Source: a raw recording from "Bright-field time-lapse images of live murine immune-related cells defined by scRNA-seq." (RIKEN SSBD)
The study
The depositors filmed single live mouse cells without labels, then isolated each with an automated cell picker and profiled it by single-cell RNA sequencing, which gave its type. One set covers three cell lines (T cell, leukemia, hematopoietic progenitor), the other primary blood cells.

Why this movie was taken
It is one of many recordings made to pair a live cell's appearance over time with its sequencing-defined type; it was not chosen for any event. It shows one cell assigned to the T cell line, apparently imaged in a mixture of the three lines (inferred from the file name). Greyscale transmitted light, 20x objective, one focal plane; brightness is optical contrast and depends on focus, not a reporter. 30 frames, 1 min apart, 0 to 29 min. The field is 32 x 32 µm, 0.08 µm per pixel after 4x bicubic enlargement (original 0.32 µm), with fixed contrast and no frames dropped or averaged. The crop appears re-centred on the cell in each frame, so travel cannot be read, and surrounding objects may shift because the crop moves. No treatment is recorded; medium, temperature and substrate are unknown.

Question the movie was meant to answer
What do the shape, outline and internal texture of this cell look like, and do they change over 29 min?

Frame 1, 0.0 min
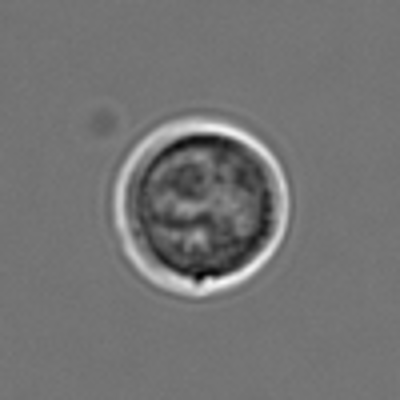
This is a single cell of a mouse T cell line, a lymphoid cell that grows in suspension. A large nucleus normally fills most of such a cell, leaving a thin layer of cytoplasm with mitochondria and vesicles. Beneath the membrane, an actomyosin cortex under tension pulls the cell toward a sphere. When T cells polarise or crawl, they locally loosen or rebuild that cortex, making a leading edge and a trailing uropod. The recording asks how much of this shape and texture change an undisturbed cell shows over 29 minutes, so that its appearance can be paired with its transcriptome.

At the start the cell is rounded and unpolarised, with no lamellipodium or uropod, as expected for a weakly adherent cell whose cortical tension dominates. It measures about 10 µm across at the dark rim and 14 µm including the bright surround, which is largely refraction at a spherical edge. One small nub breaks the margin on one side, possibly a short protrusion, a tiny bleb or attached material. The sharp, continuous outline suggests an intact membrane, though no viability dye confirms it. Inside, refractive-index differences give a coarse mottling, probably chromatin, nucleoli and overlying organelles, but no nuclear envelope can be traced with confidence, so cell-cycle stage remains open.

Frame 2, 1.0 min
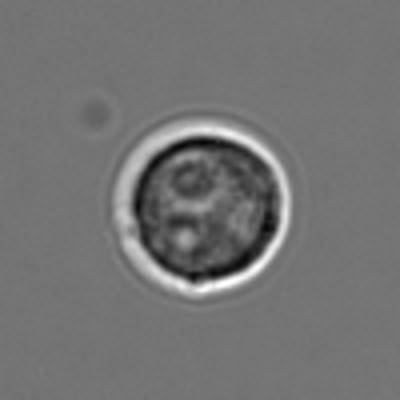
The cell stays rounded and unpolarised, so cortical tension still dominates and no leading edge has formed, but its internal texture has changed within a minute. A ring-like body about 3 µm across is now clearer, while the dark band below it has shortened and the bright patch beside that band has become a compact spot. Organelles stirred by motors and cytoplasmic flow could shift this far in a minute, and the ring could be a nucleolus with surrounding chromatin or a vesicle. A slight tilt of the cell or a focus change would do the same, and the sharper, more even dark rim favours some contribution from these.

A small clockwise turn probably contributes as well: the interior pattern is best matched by about 10 degrees of turn, and the marginal nub moves about 5 degrees the same way. The nub is also blunter. It may be a small protrusion being drawn back into the cortex, though attached material remains possible. The opposite flank looks slightly more angular, too subtle to call polarisation.

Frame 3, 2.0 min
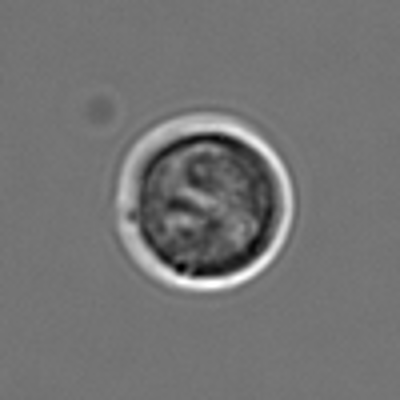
The cell turns clockwise while staying round. The ring-like body, the dark band and the bright patch across from them all move around the centre, by roughly 20 to 25 degrees, and the band has tilted the same way. Such coordinated movement fits a loosely held cell rolling in the medium better than organelles being moved independently by motors. The ring has also opened and the band lengthened, so some out-of-plane tilt, focus change or internal rearrangement probably adds to it.

The surface moves the same way but less: the dark granule at the rim, where the pointed bump was, and a second submicron body outside the rim both advance only about 10 to 13 degrees. Tilt about an oblique axis could produce this difference, and slight slippage of the cortex over the interior cannot be excluded. The margin is smoother, because the bump has flattened and the angular flank has rounded. Cortical tension could have drawn a small protrusion in, or the turn may have carried it out of profile. The outer body is sharper than before, perhaps a protrusion tip or attached particle.

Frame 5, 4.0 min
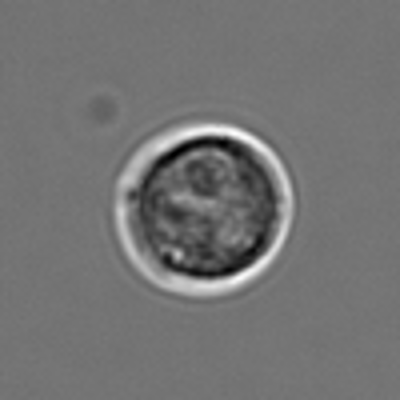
The cell stays unpolarised, but its shape is not static. At 3 min it becomes slightly oval, about 6% longer than wide, with the flank carrying the small external body and the opposite flank both drawn out into blunt points. By 4 min the points are softer, but the cell is still about 4% elongated, with a slight shoulder and a flatter stretch of rim beside the body. Opposite bulges of this kind could come from uneven cortical tension, or from a slightly non-spherical cell turning a different profile toward the viewer. Neither point grows into a leading edge.

The external body and the dark rim granule have both moved about 20 degrees clockwise since 2 min, so the body probably stays attached to the cell. The interior has hardly turned over the same two minutes: the ring-like structure keeps its place, though it looks more closed, and the dark band has faded without following the rim. This weakens my earlier reading of a simple rigid turn: the cell may be tilting out of plane, or its cortex may be shifting relative to the interior. A bright spot beside the granule could be a vesicle, or a focus effect.

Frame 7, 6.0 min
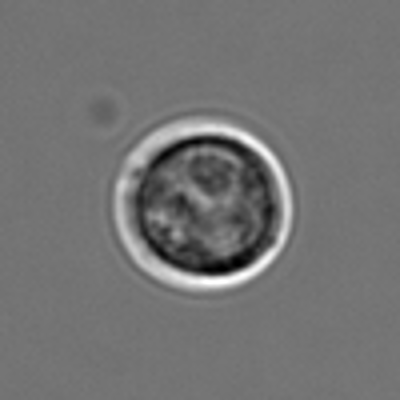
The cell keeps the slight oval shape it took at 3 min, and probably turns slowly as a unit. Its outline is still nearly 4% longer than wide at 5 and 6 min, so the deformation is held for minutes rather than springing back at once. That could reflect sustained uneven cortical tension or a slightly non-spherical cell seen from one side.

The small external body moves another 15 degrees clockwise, at about the same pace in each minute. This time the interior follows by a similar total, about 15 degrees, nearly all of it in the second minute: the bright bar beneath the ring-like structure tilts clockwise and the dark patch below it shifts the same way. The matching totals weaken my suggestion that the cortex was slipping over the interior, and favour passive rolling of a loosely held cell, although the two did not move in step.

The bright spot does not fit in-plane rotation alone. It moved inward by about 1.4 µm in the first minute, while the dark granule beside it left the rim, so the cell may also be tilting, or vesicles may be moving on microtubules. The ring briefly blurred, then reappeared as a darker oval domain of about 4 µm with a bright border. This could be a nuclear lobe or a large nucleolus with its chromatin, newly in focus; growth in two minutes is less likely. No leading edge forms.

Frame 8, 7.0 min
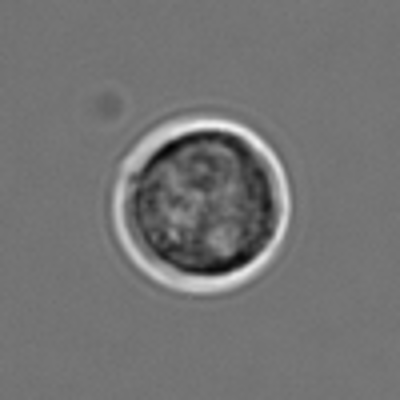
The cell rounds up, losing the slight oval shape it had held since 3 min: its diameters now agree to about 1%. Relaxation of cortical tension toward an even state would do this, as would a turn that brings a rounder profile into view. Its in-plane turning has paused or slightly reversed, while its interior texture keeps changing. The small external body sits about 5 degrees back from its previous position, and the bright spot and dark granules on the flank below it have barely moved. The steady clockwise roll I described through 6 min therefore did not continue.

The upper oval domain has lost its clear border and the bright bar beneath it, and now shows a small bright centre between dark patches. Across the cell, a diffuse pale area has condensed into a patch about 2 µm wide. With the flank granules nearly fixed, in-plane rotation cannot explain this. Chromatin or overlying organelles may have shifted, but slight tilt or defocus could also do it.

The external body now seems to touch the rim, where the outline has a faint corner, which supports attachment to the surface. Overall size holds, with no leading edge.

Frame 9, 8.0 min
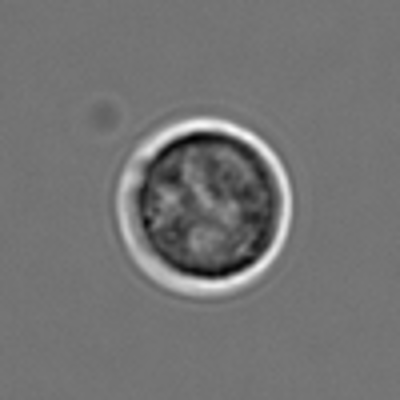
The cell has resumed its clockwise turn, and faster than before, so the pause at 7 min was brief. Several interior structures move together: the pale patch swings roughly 30 degrees around the centre, the bright spot and dark granules on the flank shift about 20 to 30 degrees toward the rim, and the upper mottled domain appears displaced the same way. This coherence favours passive rolling of a weakly held cell over independent organelle transport.

The marginal body lags, at about 10 degrees. Its dark core has faded, leaving a pale shallow notch in the surround. It may have tilted out of focus, or it may be a protrusion being drawn in; cortical slippage over the interior is possible again.

A pale band several microns long now crosses the centre, perhaps a gap between chromatin domains or a nuclear fold brought into focus by tilt. It cannot be called a division furrow, because the outline remains round and unpolarised.

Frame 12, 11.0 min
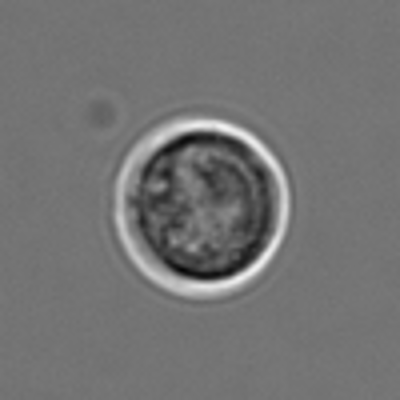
The cell stays round and unpolarised, and its turning has stalled: the pale band between the domains keeps nearly the same orientation throughout. The faster clockwise roll I described at 8 min therefore did not continue. A cluster of bright and dark granules on the flank instead shifts perhaps 20 to 30 degrees counterclockwise, and the marginal notch gives way to a small dark nub further round the same way. With the band fixed, this suggests the periphery may move partly independently of the interior, although tilt could bring different granules into focus.

By 11 min a thin pale arc, about 1.4 µm inside the outline, runs parallel to the opposite flank. It may be the nuclear edge beneath a thin cytoplasmic layer, as expected for a lymphoid cell, but a diffraction fringe could look similar.

That flank also shows brief flattening, low at 10 min and higher at 11 min, leaving a blunt corner. Small fluctuations in cortical tension could cause this; no protrusion grows from it.

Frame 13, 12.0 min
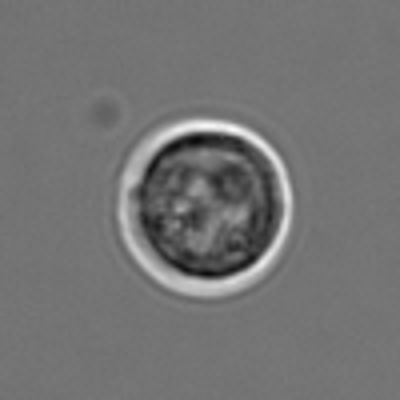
The cell's interior is rearranged more than a simple in-plane turn can explain, while its outline changes little. The blunt corner on the flank opposite the nub has smoothed out within a minute, as expected if cortical tension recoils a small local deformation, but the cell as a whole stays about 3% longer than wide. The nub persists and moves only 5 to 10 degrees clockwise, so this part of the surface has turned little.

Inside, the pale band has broken into separate patches with a dark domain between them, which weakens the idea of a stable gap or nuclear fold. The bright flank spot is gone from beside the rim, and a similar spot lies about 2 µm further inward. If it is the same vesicle, it moved opposite to the nub; a tilt bringing different organelles into focus is at least as likely.

The thin pale arc now continues around the top of the cell. That modestly supports a nuclear edge beneath peripheral cytoplasm, although a diffraction fringe could also follow the outline.

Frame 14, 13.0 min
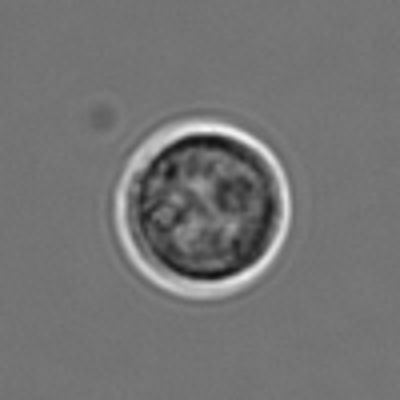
The cell turns largely as a unit again, with surface and interior moving together by roughly 20 degrees clockwise in one minute. The dark domain on the upper flank, the pale patches below and across from it, and the bright spot near the nub all shift by similar angles, and the nub moves about 15 to 20 degrees. That agreement favours passive rolling of a weakly held cell and gives no support here to slippage of the periphery over the interior.

Some tilt or focus change probably adds to the turn: a compact dark granule, perhaps a vesicle, appears inside the rim near the nub, which has become fainter. The pale arc is also harder to follow, so its identity as a nuclear edge is less secure. A narrow oblique pale line again joins the central patches, so their separation at 12 min need not have been lasting rearrangement. The outline stays round, with no polarisation.

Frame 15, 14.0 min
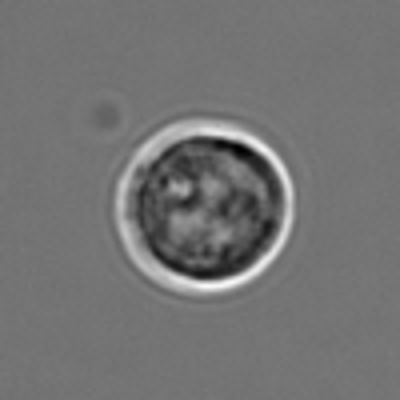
The cell keeps turning clockwise for a second minute, with most interior structures moving together. The dark domain on the upper flank and the lower pale patches with their neighbouring dark granule advance together, by a little over 20 degrees. This coherence again supports passive rolling of a weakly held cell. The marginal nub barely advances, however, so it is not a reliable marker of whole-cell rotation.

Near the nub, a compact bright patch now sits above a dark arc, where a pale ring-like structure lay lower at 13 min. These could be vesicles carried round by the turn, with tilt or focus altering their appearance. The narrow pale line has dissolved into patches again. A nuclear fold fixed in this plane would not vanish so readily, but one tilting out of focus could.

The cell is no larger, but its outline is less even, with mild flattening at the lower flank opposite the nub. Small cortical fluctuations or a tilted, imperfect sphere could explain this; no leading edge or uropod appears.

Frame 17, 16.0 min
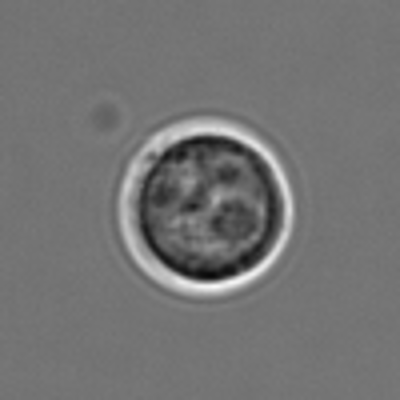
The cell pauses its turn for a minute while becoming rounder, then rolls clockwise again as a unit. From 14 to 15 min the nub and the large dark domain near the flank opposite it hardly rotate, although the interior texture sharpens, which suggests tilt or focus more than transport. The uneven, flattened margin has already smoothed by 15 min, with the cell's diameters agreeing to about 1%, consistent with cortical tension or a changed viewing angle. By 16 min the domain, a smaller dark body above it and the nub all advance by about 15 to 20 degrees. The nub therefore tracks the turn this time, unlike at 14 min, so surface and interior need not be slipping.

The domain, now a clearer oval about 3.5 µm long, and the 1.5 µm body keep their separation roughly constant, as if held in one structure. They could be nucleoli or dense chromatin in a large nucleus, which would favour interphase, but overlying organelles are not excluded. Near the nub, a small ring-like body, perhaps a vesicle, appears at 15 min but is lost by 16 min. No polarity develops.

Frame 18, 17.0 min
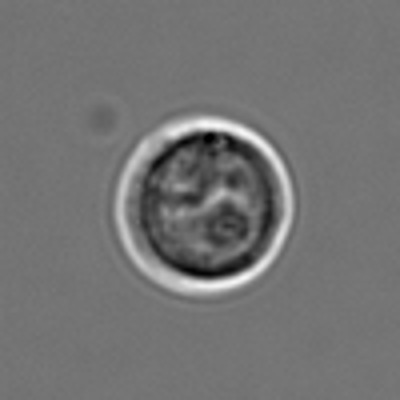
The cell keeps rolling clockwise largely as a unit, but more slowly. The oval domain, the smaller dark body above it and most of the texture around them advance by roughly 10 to 15 degrees, and the first two keep nearly the same spacing. This supports their being held in one structure, probably a large nucleus, rather than moved separately by motors.

A pale, bent band again separates these dark domains. A fold or chromatin gap drifting in and out of focus would explain its repeated return. The oval domain now shows a pale ring around a dark centre, which could be nucleolar structure or just a focus effect.

A dense granule with a bright speck beside it appears at the rim, perhaps a vesicle carried there by the turn. The nub has faded to a slight notch, so retraction and tilt remain possible. The nearby margin is mildly flattened, but no leading edge forms.

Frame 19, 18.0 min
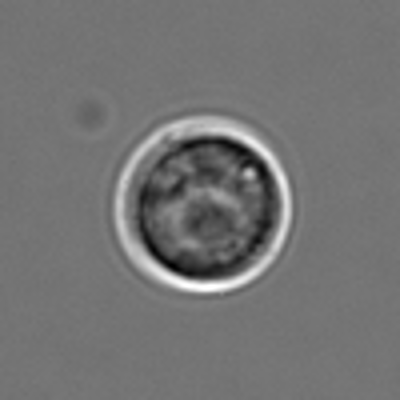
The cell probably rolls out of plane this minute, so the clockwise turn seen through 17 min is no longer the main movement. The oval domain, the smaller dark body above it, the dark spot across from them and the pale bent band between them all shift the same way, mostly by 1.2 to 2 µm. The oval moves from the flank almost to the centre yet stays about 3.6 µm from the smaller body. This again suggests one connected structure, probably the nucleus. The nucleus could instead be sliding within the cytoplasm, but a large lymphoid nucleus normally has little room for that.

A bright, vesicle-like spot now lies near the opposite flank. If it is the rim speck from 17 min, it moved against the interior group, as material on the opposite face of a rolling cell would; a different vesicle coming into focus is equally possible. Small granules also appear along the flank the oval left, perhaps peripheral cytoplasm. The oval's ring-like centre has blurred, so that detail was probably focus-dependent. The outline stays round and unpolarised.

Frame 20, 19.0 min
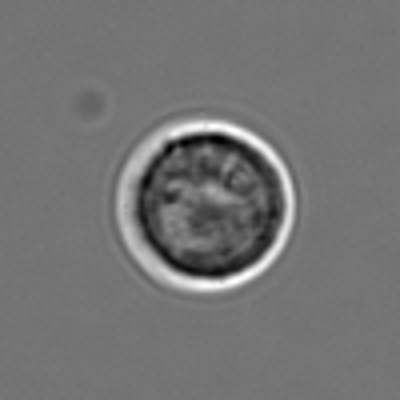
The cell has almost stopped rolling, and what turn remains is slightly backward, about 6 degrees counterclockwise. The central dark domain and the pale band above it stay within about 0.5 µm of their earlier positions, and the dark spot on the flank drifts only slightly. The 1.2 to 2 µm shift at 18 min was therefore a brief movement, as expected of a weakly held cell turning in fits.

The texture still changes. The bright vesicle-like spot is gone, and a ring-like body about 2 µm across lies in nearly the same place. This could be the same vesicle at another focal height, or a neighbouring organelle tilted into view; a vesicle swelling this much in a minute is less likely. The oval is less distinct, and a thin pale arc again runs inside one flank, modestly reviving the nuclear-edge reading.

The rim has sharpened where it was blurred near the nub, now forming a small dark corner. Local cortical tension or tilt could do this. The cell's size is unchanged and no leading edge forms.

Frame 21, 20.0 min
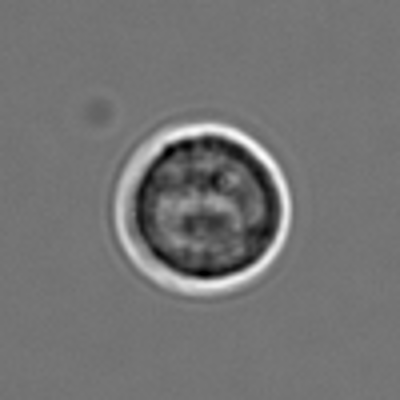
The interior moves again while the surface stays almost still, so the near-stop at 19 min was short. The movement is not uniform. The central dark domain shifts about 0.7 µm away from the nub side, and the texture below and beside it is best matched by a clockwise turn of about 15 degrees. The pale band levels out the other way, and the ring-like body moves counterclockwise toward the cell's midline. The small dark corner left by the nub hardly changes angle. A turn about an axis tilted out of the viewing plane could move different depths in opposite directions, although the nucleus could be shifting a little within the cytoplasm.

The ring-like body, having moved about 1 µm, now looks like a bright spot against a dark granule. Its persistence supports a real vesicle or organelle, probably at another depth or carried by cytoplasmic transport; its changed contrast may be focus.

The pale band now arches over the central domain, perhaps a chromatin-poor zone beside a nucleolus. The outline remains nearly round, with no polarity.

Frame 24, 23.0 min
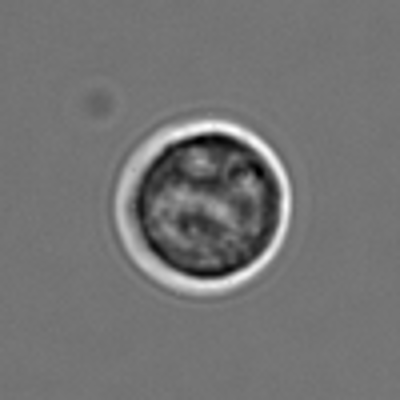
The cell briefly deforms and rounds up again within a minute, then its interior turns clockwise. At 21 min it is about 4% longer than wide, flattened beside the nub and on the opposite lower flank, while the interior turns back by about 6 degrees. By 22 min the outer contour is nearly round again. A faint grey zone, about 0.7 µm wide, then separates the dark rim from the bright surround on that lower flank, and is gone by 23 min. Shallow blebs or thin cortical folds could do this: in Arp3-depleted T cells, blebs expand and retract in under a minute [PMC7028084]. Focus or tilt is at least as likely, because zones of similar width appeared there at 9, 14 and 18 min. The wider zone beside the nub says less still, since a band about 1 µm wide has lain on that side through most of the recording, however far the cell had turned. No leading edge follows.

From 22 to 23 min the pale band, the central dark domain and the bright vesicle-like spot all turn clockwise, by about 20 to 30 degrees. This agreement favours rolling again, and the vesicle now moves with the nuclear-looking group, unlike at 20 min. It also drifts outward, so some tilt or transport remains likely. The nub fades without following the turn.

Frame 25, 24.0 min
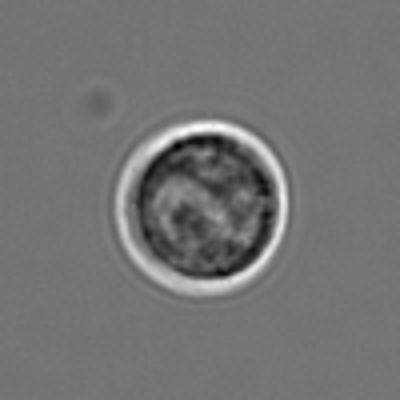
The cell keeps turning clockwise, largely as a unit. The pale band above the central dark domain tilts about 10 to 15 degrees further, the domain shifts slightly with it, and the bright vesicle-like spot near the flank appears to advance by about 20 degrees. That fits continued passive rolling of a weakly held cell, though the larger shift near the edge leaves room for some tilt or local transport.

The dark granule beside that spot no longer stands apart. The adjacent rim is now broken into dark segments with a pale gap about 1 µm wide, so the granule may have merged visually with the rim as it rolled outward. A thin grey zone also returns outside the dark rim on this flank, resembling the one at 22 min. Shallow blebbing or a cortical fold could explain both, but a focus change is at least as likely, because the internal texture is softer too. The outer contour stays round, without polarity.

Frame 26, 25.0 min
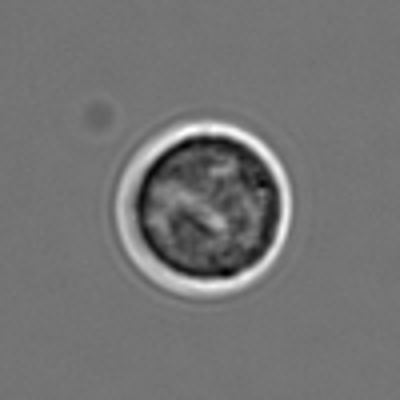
The clockwise turn has stopped, and the cell looks slightly tilted rather than rolled further in plane. The pale band straightens and leans back about 10 degrees the other way, and the dark thickening on the lower rim barely shifts. The central dark domain has narrowed to an oblique slit about 2.5 µm long beside the band. This pairing could be a nuclear fold or a chromatin-poor gap now seen more edge-on, though a small focus change would sharpen it too, and chromatin movement cannot be excluded.

A dark granule with a bright speck, probably vesicular, lies almost where the rim looked broken at 24 min, with a continuous rim now outside it. The gap I described was therefore probably this material and focus rather than a disrupted margin. The grey zone on this flank has gone, so any shallow bleb or fold there was short-lived. The cell remains round and unpolarised.

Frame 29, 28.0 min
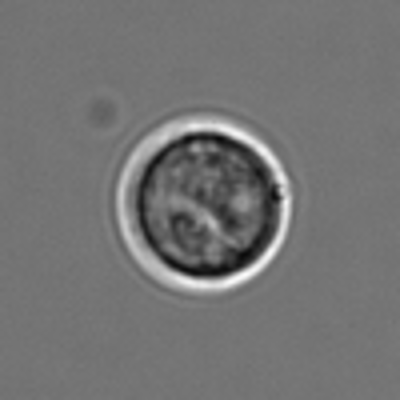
The interior has nearly stopped turning while material at the cell's edge moves. The pale band keeps almost the same orientation throughout and lengthens to about 6 µm, separating two mottled domains. This persistence makes a nuclear fold or chromatin-poor gap between lobes more plausible, although contrast within both domains still changes each minute, probably with small tilts or focus shifts.

The dark granule with its bright speck lies close to the rim at 26 min, inside it at 27, then outside it at 28, nearly 2 µm farther out. My 25 min reading of an internal vesicle is therefore less secure: it may be a small projection or attached particle on the surface, previously seen against the cell body. Rolling alone would probably have displaced the band more, so local cortical movement, or a different granule coming into view, is possible.

The outline stays even, with diameters agreeing to about 1 to 2% in each frame. Cortical tension still seems to dominate, with no leading edge.

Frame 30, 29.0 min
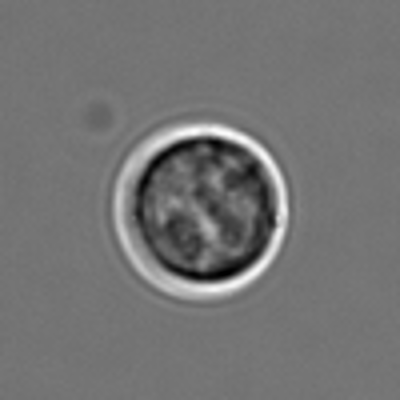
The cell moves again, ending the pause I described at 28 min, but not as one rigid in-plane turn. The granule at the margin moves about 15 to 20 degrees clockwise around the edge, and the pale band tilts about 15 degrees the same way. The mottled domains on either side of the band turn less, mostly by under 10 degrees, and the centre shifts by about 1 µm. Rolling about an axis tilted out of the viewing plane would fit this mixture; some slip of the surface over the interior, or local displacement of the granule, cannot be excluded. The granule stays at the outer edge but looks flatter, which favours a small projection or attached particle over an internal vesicle.

The band shortens to nearly 4 µm, and a dark patch appears inside the upper flank near the granule. Slight tilt or focus change is likely, though organelle or chromatin movement remains possible.

The cell ends as it began: round, about 10 µm across at the dark rim, with no sustained polarity or division seen. Over 29 minutes its texture varies far more than its outline, probably mostly because it turns.

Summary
This T-line cell behaves like a weakly held sphere: cortical tension probably keeps it round while it reorients, changing which part of a probably large nucleus and thin cytoplasm is in focus. It stays rounded and unpolarised from 0 to 29 min. The interior turns in fits, mostly clockwise, with coherent turns of about 10 to 30 degrees per minute near 2, 6, 8, 13–14, 16–17 and 23–24 min, adding up to roughly 200 degrees. In-plane turning nearly stops near 3–5, 7, 9–12, 15, 19, 21–22 and 25–28 min. Out-of-plane tilt is likely at 18, and probably contributes at 20 and 29 min. "Rolling" in my notes is better called spinning when the turn is about the viewing axis.

A body at the margin keeps pace with the interior overall from 1 to 6 min, but marginal nubs often lag later, so surface and interior may not always turn together.

The clearest shape change is a slight oval, 4 to 6% longer than wide, from 3 to 6 min, lost by 7 min. Weaker elongation or flattening occurs at 11–12, 14 and 21 min. Cortical tension changes could do this, though a turning, imperfect sphere could mimic it. Granules near the rim cannot be followed securely as one object. No leading edge, uropod or division appears.

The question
The movie answers this clearly for the outline and partly for texture. The cell is nearly spherical, 10.2 to 10.6 µm across at the dark rim, with no lasting change in size, and a margin broken only by small nubs and shallow deformations.

Its interior is coarsely mottled and changes every few minutes: a ring-like body at 0 min, a pale patch at 7, scattered patches at 14, a central dark domain at 20 and an oblique pale band at 29. Turning and tilt probably explain most of this. One focal plane without labels cannot separate them from focus drift, chromatin movement or organelle transport.

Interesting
1. The turning rate, about 13 degrees per minute (root mean square), is of the order expected from thermal motion: I estimate about 20 for a free 11 µm sphere in water. The clockwise bias is larger than an unbiased random walk would usually give (p about 0.002), and another rounded cell of the same line shows no net turn. A faint neighbouring object also stays within about 2 µm of its initial position relative to the cell, closer than free diffusion would predict if that object is fixed. The cell may be loosely tethered or confined, with weak flow turning it, or the object may move with it. Confidence is moderate. Uncropped tracking, with fixed cells and beads as controls, would test this.

2. A pale band separates dark domains at 8–11, 17–20 and 22–29 min. It could be a nuclear fold or chromatin-poor gap, perhaps not the same one each time. In another cell of this line a nuclear outline is plain, so its absence here may be a matter of focus or orientation. Confidence is low to moderate. A DNA dye, a lamin reporter and z-stacks would decide.

3. Brief grey zones at the margin at 22 and 24 min could be shallow blebs, which expand and retract in under a minute in Arp3-depleted T cells, though control cells there showed none [PMC7028084]. Zones of similar width recur on the same sides of the field through much of the movie, however the cell has turned, so focus or illumination is more likely. Confidence in blebs is low. Faster imaging with membrane and F-actin reporters would test this.

